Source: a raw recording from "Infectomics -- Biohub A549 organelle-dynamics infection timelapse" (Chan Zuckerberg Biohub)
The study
Live A549 human lung adenocarcinoma cells carrying a fluorescent reporter and a viral-infection sensor are imaged in 3D over time by light-sheet fluorescence and label-free microscopy. With this marker, uninfected cells (8 fields) and cells given Zika virus at MOI 5 (8 fields) were filmed.

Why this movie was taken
It is one uninfected control field, with no virus or vehicle added, from a systematic collection; it was not chosen for an event. Top: fluorescence, green = G3BP1 (cytosolic; gathers in stress granules), magenta = mCherry infection sensor. From general knowledge, such sensors are anchored in the endoplasmic reticulum and move into the nucleus when cut by the viral protease. Bottom: label-free phase of the same field, one plane. 100 frames, 10 min apart, 15 to 31.5 h after the plate's other wells were infected; 0.189 µm per pixel. The fluorescence projection may not span the whole cell depth; gamma is 0.7 and the brightest parts can saturate. Bleaching, drift and focus are uncorrected. Fields of one well may overlap.

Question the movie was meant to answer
Without virus, how do G3BP1, the sensor and the cells' appearance behave over these hours, as a baseline for infected wells?

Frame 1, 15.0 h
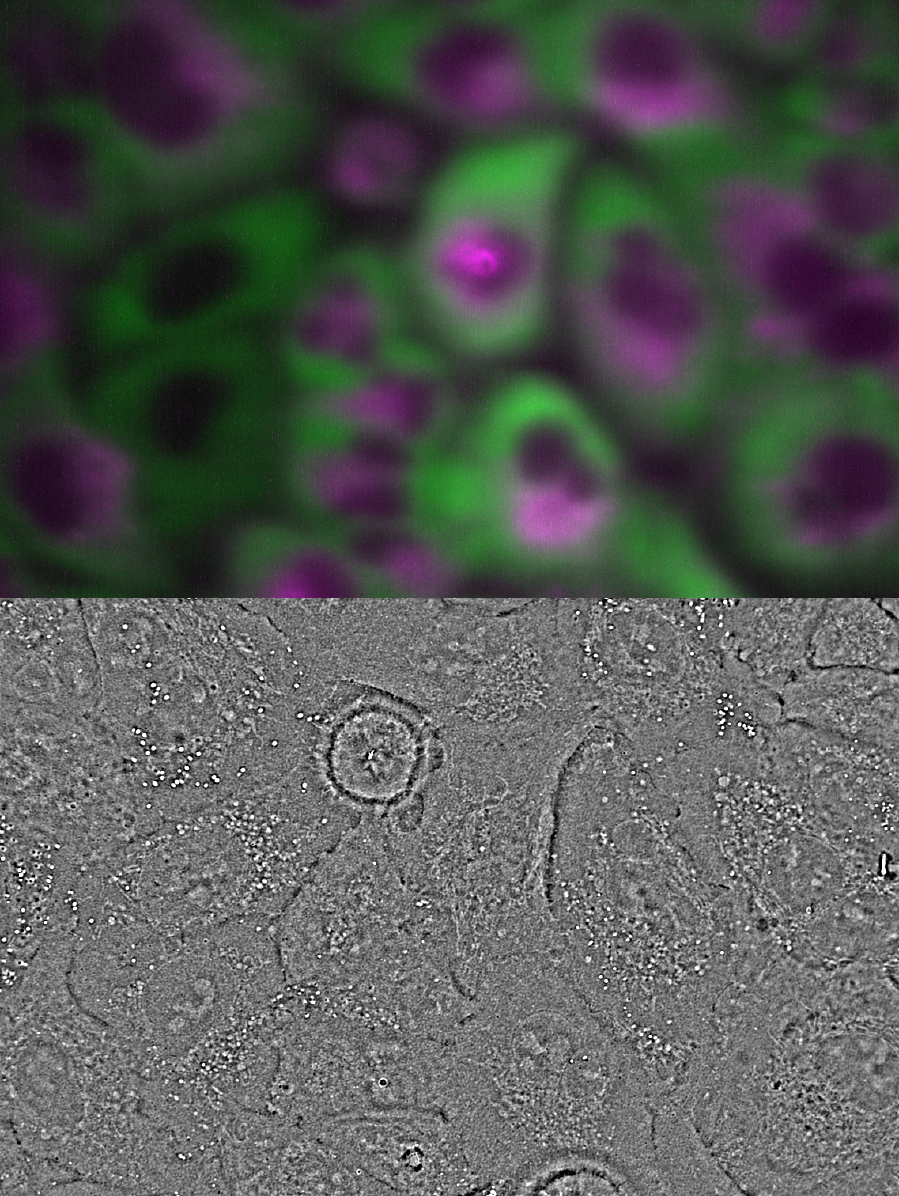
These are A549 cells, a lung adenocarcinoma line with alveolar type II-like features, packed into a nearly continuous sheet. G3BP1 is an RNA-binding protein that normally stays dispersed in the cytosol. In other work, when stress halts translation initiation, released mRNA drives it to condense into stress granules, and Zika virus is reported to interfere with this [PMC6613768]. In similar reporters, a fluorescent protein stays on the ER until viral protease frees it to enter the nucleus [PMC9640912]. Without virus, this field tests how steady both readouts are.

The cells look unstressed: G3BP1 fills the cytoplasm smoothly, is largely excluded from nuclei and forms no distinct granules, though the blur could hide small ones. The sensor mostly gathers beside nuclei, as expected for dense perinuclear ER. Its faint signal over nuclei is absent from two neighbouring cells that have G3BP1 but almost no sensor, so it comes from the sensor, either ER above or below the nucleus or a small nuclear pool that needs no viral cleavage. One cell holds an intense central focus, probably clustered or overexpressed sensor; without virus, it warns against reading brightness as cleavage.

In phase, flat cells show nucleoli and refractile granules, probably lipid droplets or lamellar bodies. One cell has rounded up, probably for mitosis, although its small side blebs leave early death possible.

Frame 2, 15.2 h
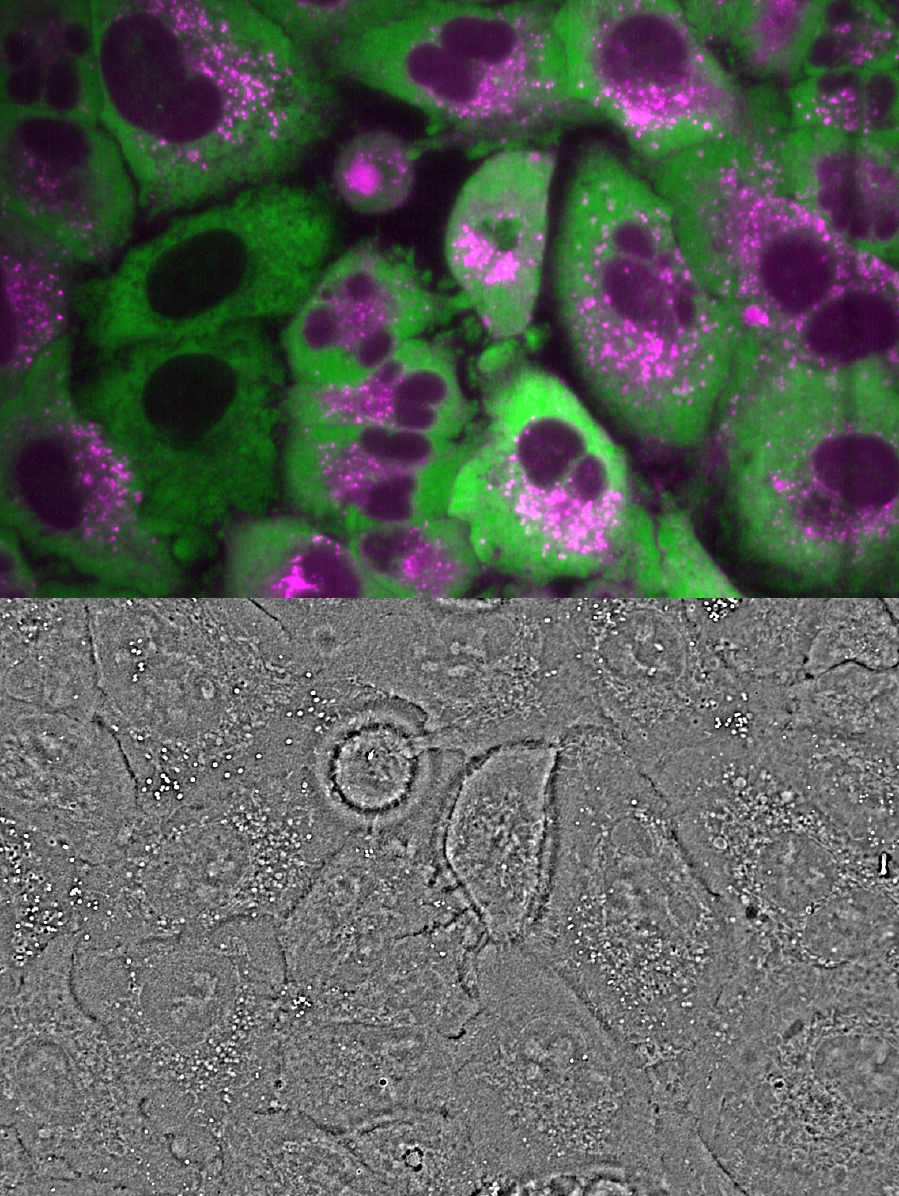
Bringing the cells into focus accounts for most of the apparent change: the sensor's puncta and the lobed or multiple nuclei were probably there at 15.0 h. G3BP1 remains diffuse with no clear stress granules, now a firmer baseline. The sensor's perinuclear puncta look more like endolysosomes or aggregates than an ER network, and its faint, even signal inside sharply bounded nuclei favours a small nuclear pool without virus. The lobed and multiple nuclei suggest earlier faulty divisions.

One cell really did change: it drew in its edges, leaving strands and G3BP1-containing fragments attached to neighbours, and gained a strong phase outline. G3BP1 now fills most of its interior around a small, irregular exclusion instead of a large nucleus, as expected if the nuclear envelope has broken down around condensed chromosomes. Early mitosis is likely, though stress-driven retraction remains possible.

The cell that was already round stays a smooth, strongly outlined sphere and no longer shows its side blebs, so mitosis remains the likelier reading. Its compact sensor mass and dim G3BP1 do not decide the matter: most of a sphere lies above a flat neighbour's focal plane, and no chromosome-shaped exclusion is resolved.

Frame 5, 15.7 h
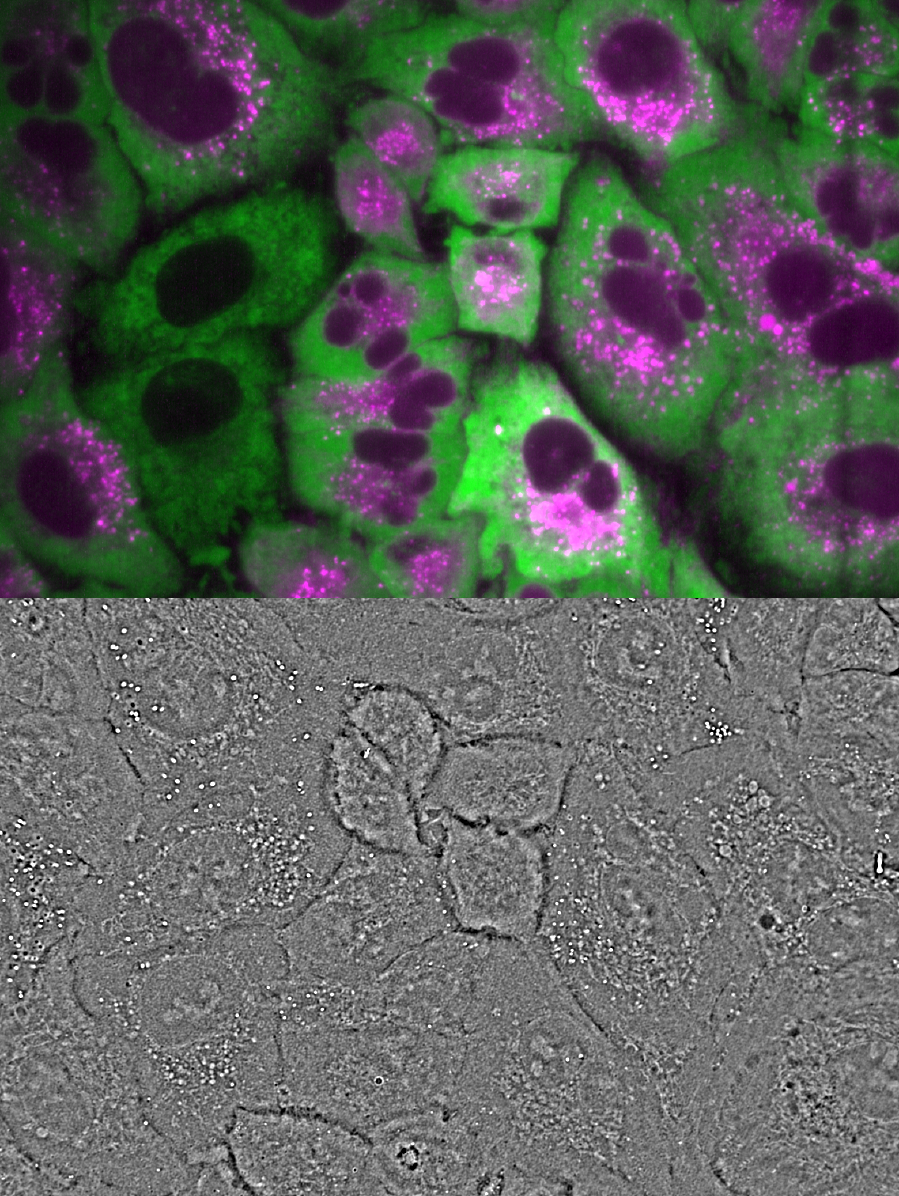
Two cells completed division. The cell that was already round split into two daughters by 15.3 h, and these now lie flattened side by side with sensor puncta in both.

The second cell rounded up around a plate-shaped G3BP1 exclusion, consistent with metaphase chromosomes, then pinched in two while blebbing strongly. In other cells, such blebs are thought to relieve cortical pressure during cytokinesis. Within about ten minutes more, its daughters lost the blebs and spread into angular shapes, showing that adhesion recovers quickly. One has a small oval G3BP1 exclusion, probably a re-forming nucleus.

A third cell, at the lower edge, appears to enter mitosis: its nuclear exclusion is intact at 15.5 h, but ten minutes later G3BP1 fills its place and the cell has drawn in its edges, as expected after envelope breakdown.

Sensor puncta lay on one side of the plate in the second cell, yet both daughters now carry them, more in one, so organelle-like partitioning is likely. G3BP1 stayed diffuse, without an evident stress-granule response. A few compact bright spots in the brightest binucleate cell carry strong sensor but no matching G3BP1 focus, so they are sensor puncta rather than granules.

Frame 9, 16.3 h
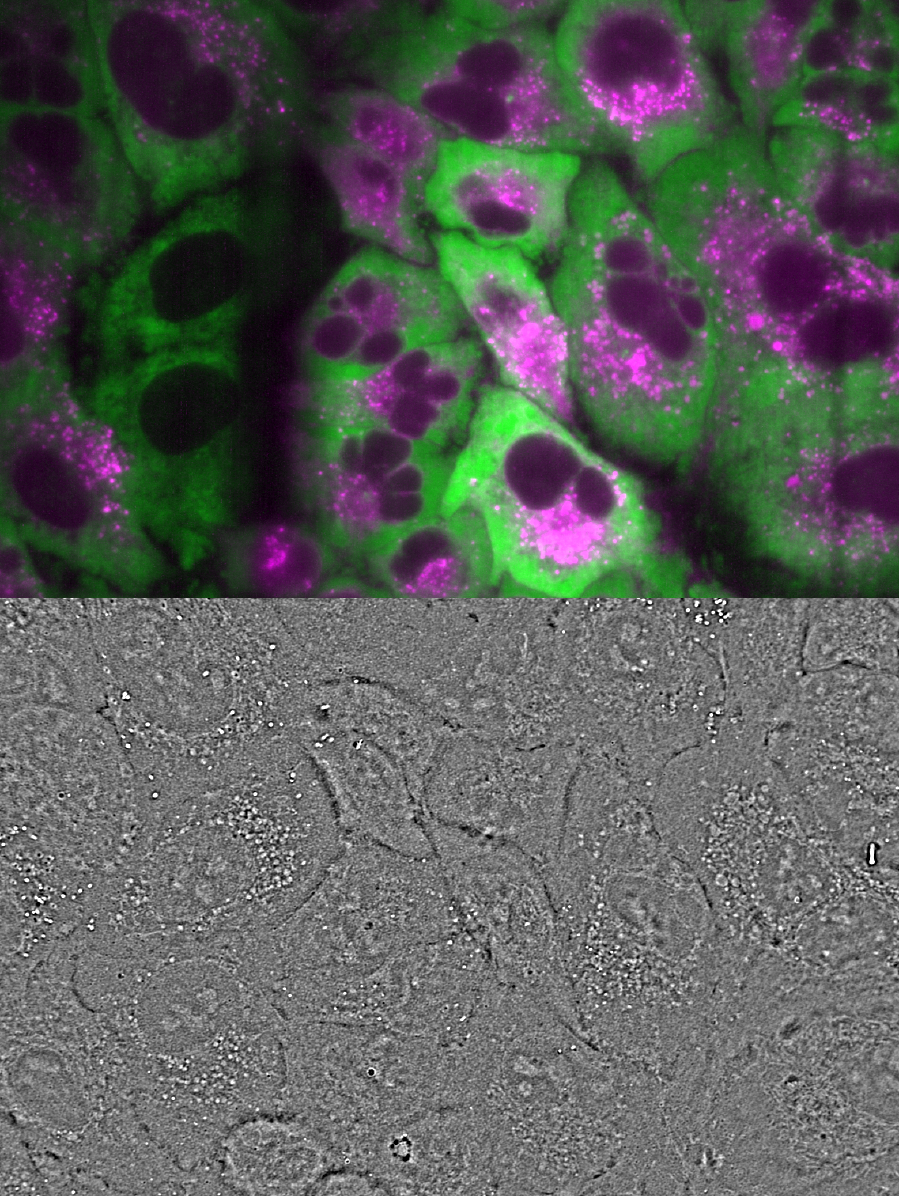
The four new daughter cells are leaving mitosis and settling back into the sheet. In the upper bright daughter, the G3BP1 exclusion grows into a broad, slightly lobed nucleus, consistent with a sealed envelope importing protein while chromatin decondenses. Its sister keeps a less distinct nucleus and wedges a tapered tip between two neighbours, its sensor puncta on that side. As the daughters thin, their strong phase outlines fade; nuclear exclusions also emerge in the dimmer pair.

The lower-edge cell runs through the rounded part of mitosis. By 15.8 h it is a sphere lying partly beyond the field, with no large nuclear exclusion. At 16.2 h a smaller rounded body wholly in view holds a small, compact G3BP1 exclusion, with another outline pressed against it at the field border; ten minutes later its phase outline is already fading. This is best read as division with one daughter in view and its sister largely outside.

Nuclear lobes in the neighbouring multilobed cells rearrange around perinuclear puncta, probably through cytoskeletal pulling or rotation. The binucleate cell's bright spots move and remain sensor-rich. G3BP1 stays diffuse; its sudden loss along one band is an illumination shadow, since phase still shows intact cells there.

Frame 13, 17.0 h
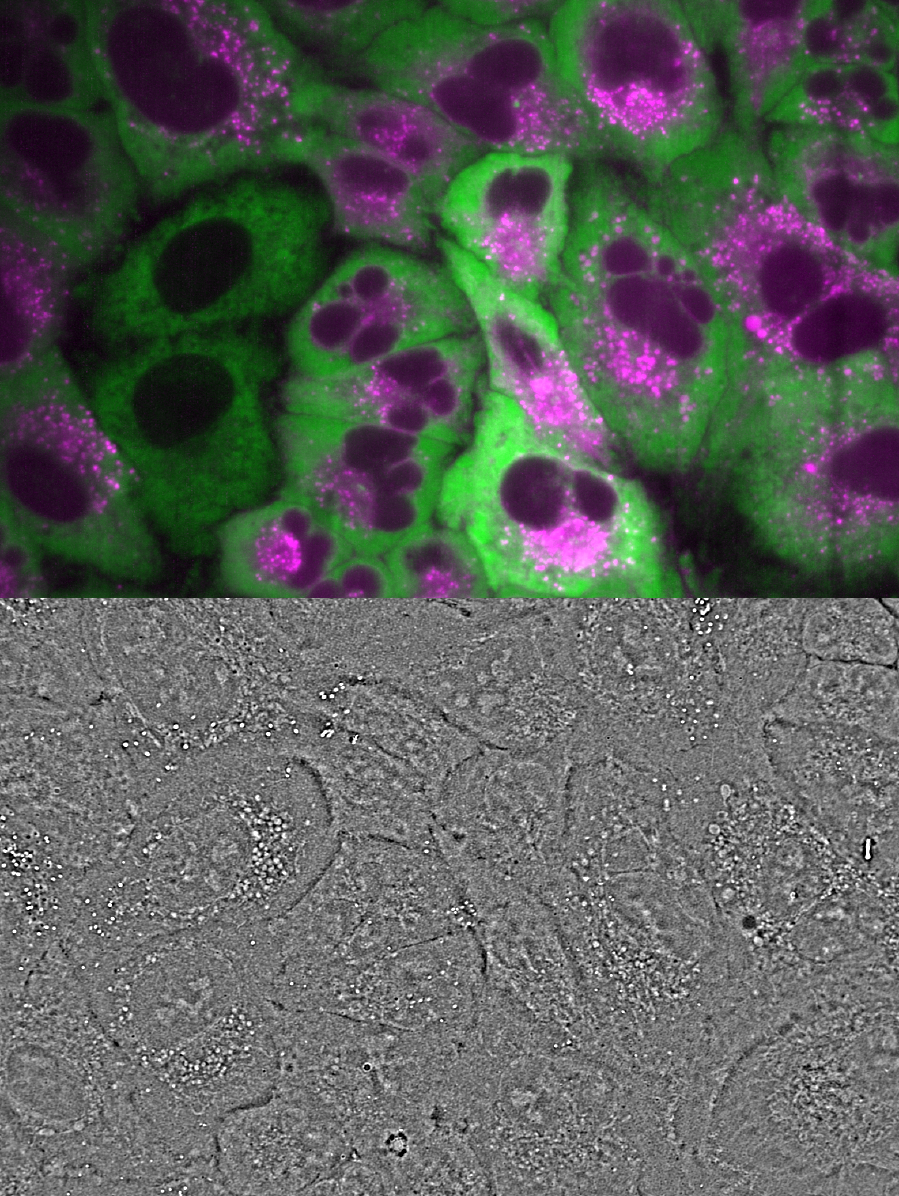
The daughter cells are rebuilding interphase organisation. In the upper bright daughter, nucleus and sensor puncta trade places: the puncta end up in one mass facing its sister, while the nucleus moves to the far side and settles into a sharper, lobed shape. This is probably microtubule motors and actin repositioning nucleus and centrosome together; in other cells, a centriole sometimes moves toward the cytokinetic bridge late in division, depending on the cell line [PMC2893098]. The sister's nucleus becomes a clear, elongated G3BP1 exclusion, with its puncta still on the side away from the first daughter. The dimmer pair's nuclei also sharpen as those cells flatten.

The visible lower-edge daughter is back in interphase too. By 16.5 h it has flattened around a lobed nuclear exclusion, with its puncta packed against one side, about 50 minutes after its mother's nuclear boundary disappeared. A small nucleus next to it at the field border probably belongs to its sister.

One large sensor spot beside a right-hand nucleus coincides with a dark, dense phase body, supporting an endolysosome or aggregate. With the shadow gone, G3BP1 is evenly diffuse and shows no clear stress granules.

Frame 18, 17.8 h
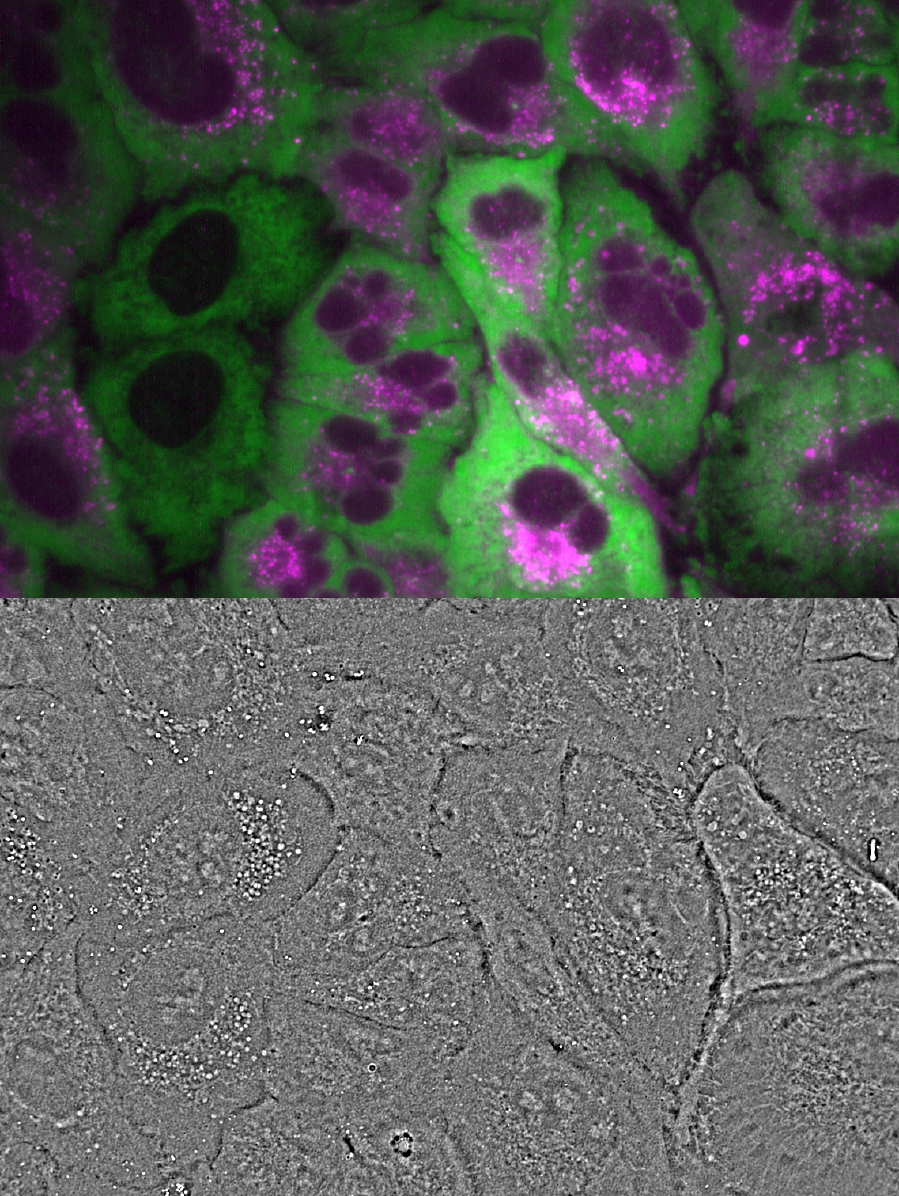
The binucleate cell on the right appears to enter mitosis. Its two nuclei stay sharply bounded until 17.7 h, while sensor puncta gather more tightly around them. Within the next ten minutes, both large G3BP1 exclusions vanish together, leaving a small, irregular central one inside a loose ring of puncta. The likely cause is nuclear envelope breakdown, with cytosolic G3BP1 flooding in around condensed chromosomes. Nuclei sharing one cytoplasm share its CDK1 activity, which would explain their synchrony; merging onto a common spindle could produce the lobed nuclei seen nearby.

The cell also pulls in its edges, opening gaps along its neighbours and gaining a strong phase outline, consistent with mitotic contraction. Loss of both nuclear boundaries together with retraction is strong evidence for mitosis; early death remains possible. The large sensor spot persists as a compact body.

The elongated daughter's nucleus becomes rounder and its tapered end lengthens beside the bright binucleate cell. G3BP1 remains diffuse, even in the contracting cell, without clear stress granules.

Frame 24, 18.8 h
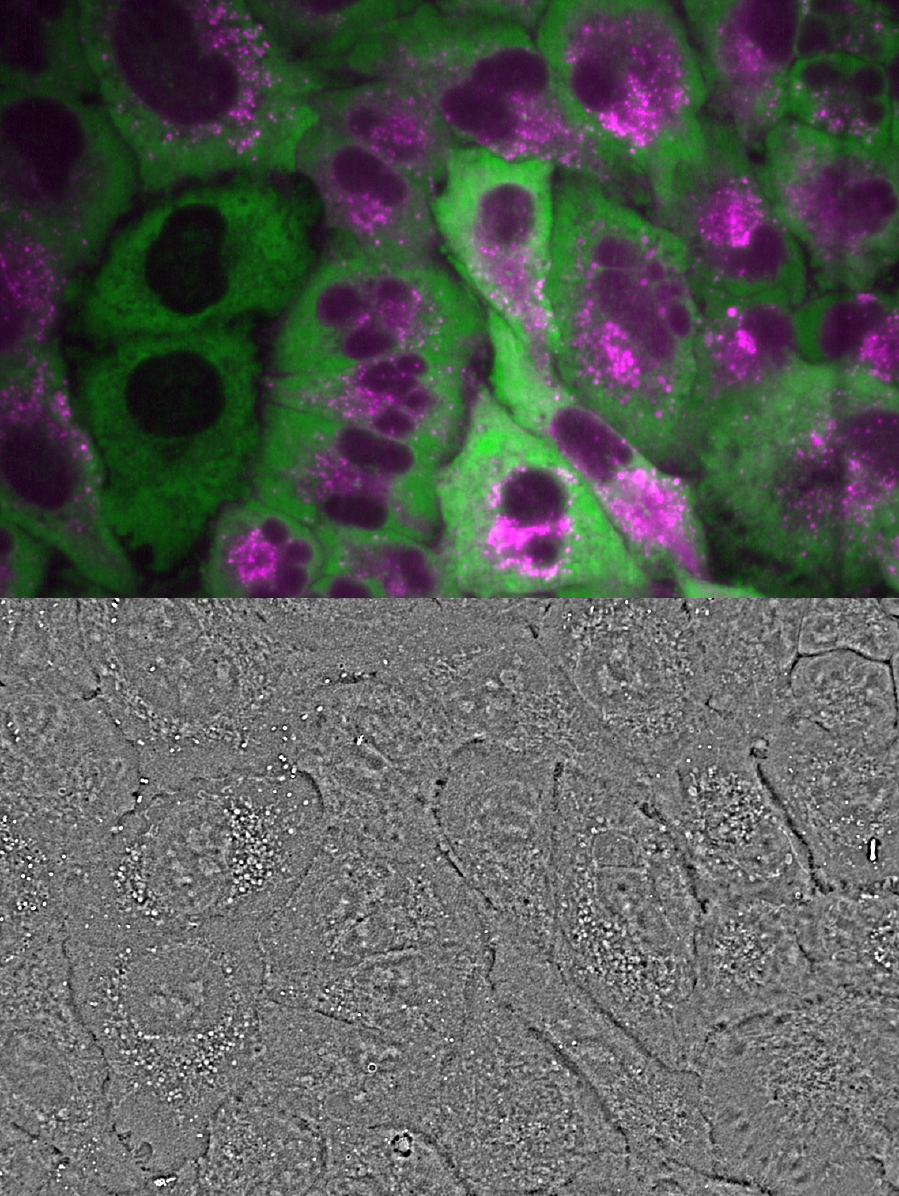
The binucleate cell does divide, which rules out early death, and it appears to make three daughters. It rounds up by 18.2 h, leaving G3BP1-containing fragments on its neighbour, then becomes lobed by 18.3 h as its puncta separate into groups. By 18.5 h there are an upper cell and two rounded lower cells, each with puncta beside a nucleus. A cell with two nuclei often carries extra centrosomes, so a tripolar spindle is likely; because the mother reached the field edge, the right-hand cell could instead be an incoming neighbour. Such divisions usually distribute chromosomes unevenly.

The daughters flatten within about 20 minutes, and the sheet largely closes around them. Their new nuclei already contain faint sensor signal, supporting a virus-independent nuclear pool.

The elongated daughter slides away from its sister into space opened beside the dividing cell, probably helped by that retraction. G3BP1 remains diffuse through division, without clear stress granules.

